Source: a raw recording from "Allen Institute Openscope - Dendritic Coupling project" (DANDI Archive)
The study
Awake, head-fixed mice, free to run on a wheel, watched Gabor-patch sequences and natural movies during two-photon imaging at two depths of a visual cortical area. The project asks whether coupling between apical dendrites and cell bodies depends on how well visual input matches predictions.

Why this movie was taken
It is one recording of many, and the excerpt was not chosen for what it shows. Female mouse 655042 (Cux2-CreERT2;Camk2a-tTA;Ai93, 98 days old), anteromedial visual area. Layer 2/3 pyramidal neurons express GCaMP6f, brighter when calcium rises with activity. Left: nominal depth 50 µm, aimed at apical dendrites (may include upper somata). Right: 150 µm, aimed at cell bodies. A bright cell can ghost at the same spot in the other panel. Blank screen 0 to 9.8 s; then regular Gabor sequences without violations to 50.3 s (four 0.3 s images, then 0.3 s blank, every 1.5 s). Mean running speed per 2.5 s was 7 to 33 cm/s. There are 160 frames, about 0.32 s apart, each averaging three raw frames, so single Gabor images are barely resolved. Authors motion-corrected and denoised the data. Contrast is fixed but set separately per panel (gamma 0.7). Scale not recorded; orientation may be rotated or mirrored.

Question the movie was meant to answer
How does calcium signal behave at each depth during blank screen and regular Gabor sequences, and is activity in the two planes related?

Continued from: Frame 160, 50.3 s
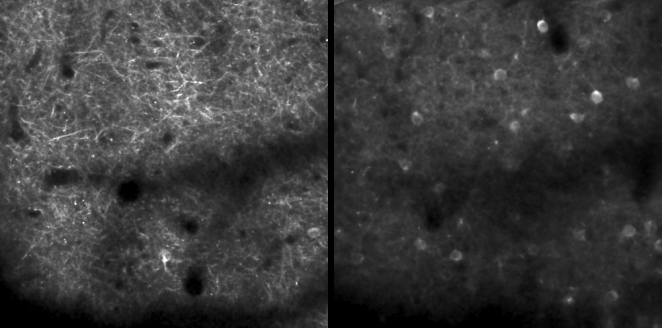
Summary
Layer 2/3 pyramidal neurons combine local input near the soma with long-range input on the apical tuft. GCaMP6f reports calcium from somatic spikes, back-propagation or local dendritic events. Throughout, a few neurons produced most visible transients while most stayed near rest.

During the blank, deep somata burst in turn (bright at 0 s, 2.8 s and 7.3 to 8.2 s) and scattered tuft segments flashed together (1.3, 2.8, 5.1 and 8.9 s). Under the Gabors the vessel-side soma burst at 10.4 s and had long active episodes. The tuft group flashed about eleven more times, including 10.7, 13.3, 15.2, 19.6, 21.8, 30.4, 36.4, 42.7 and 48.7 s, and a separate, converging dendritic tree lit near 32.2 s. Several somata fired nearly together at 37.9 s, and two repeated at 39.5 s. A process joined to one probably lit as spikes invaded it.

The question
Activity is sparse and brief in both planes, during blank and Gabors alike. Gabor onset brings no visible population-wide response, although averaging single images may hide weak ones. The best stimulus-linked candidate, the larger deep soma, fired near the fourth image in six of seven sequences from 37.9 to 47.1 s, but rarely before. The vessel-side soma rose near the second or third image in the first four sequences, then lost that timing.

The planes are related through particular neurons. The tuft group and a small deep-plane spot rise together with no measurable lag (correlation 0.83), and the spot is not a ghost; it is probably their parent's apical trunk, with the soma out of view. Three upper-plane pieces lit with the larger soma in its strongest bursts (37.9, 41.1 and 45.5 s), so they may be its tuft. The vessel-side soma coincides with the tuft group more than chance (9 of 14 onsets within a frame, about 4 expected), but it misses 5.1 and 8.9 s and fires alone at 7.9, 12.3, 25.6 and 35 s, so shared drive fits better. No continuous dendrite is traced to a deep soma.

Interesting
The same tuft segments flash together throughout, with their deep spot. In a recording from this mouse four days earlier, at least four of them also light together, so the group is stable. In layer 5, tuft signals are likewise mostly widespread and tightly coupled to trunk and soma (PMC6974354). Shared parentage is fairly sure; whether spikes or tuft input start each event is not. Imaging the trunk at several depths down to the soma, and blocking tuft NMDA receptors, would tell.

The larger deep soma locks to the fourth image only late, and its candidate branches follow only its strong bursts. Spikes often fail to invade distal branches of pyramidal cells (PMC13050696). The late locking could be image or sequence-position preference, or a change of state; confidence is low to moderate. Align all sessions to image onset, shuffle image order, and regress out running.

The vessel-side neuron keeps firing for seconds while most neighbours stay dim. This could reflect strong recurrent or neuromodulatory drive or intrinsic excitability. Epileptiform events are known but uncommon in this genotype (1 of 7 mice, PMC5604087), and one active cell does not resemble them. Compare it with pupil and running, and record targeted cells electrically.

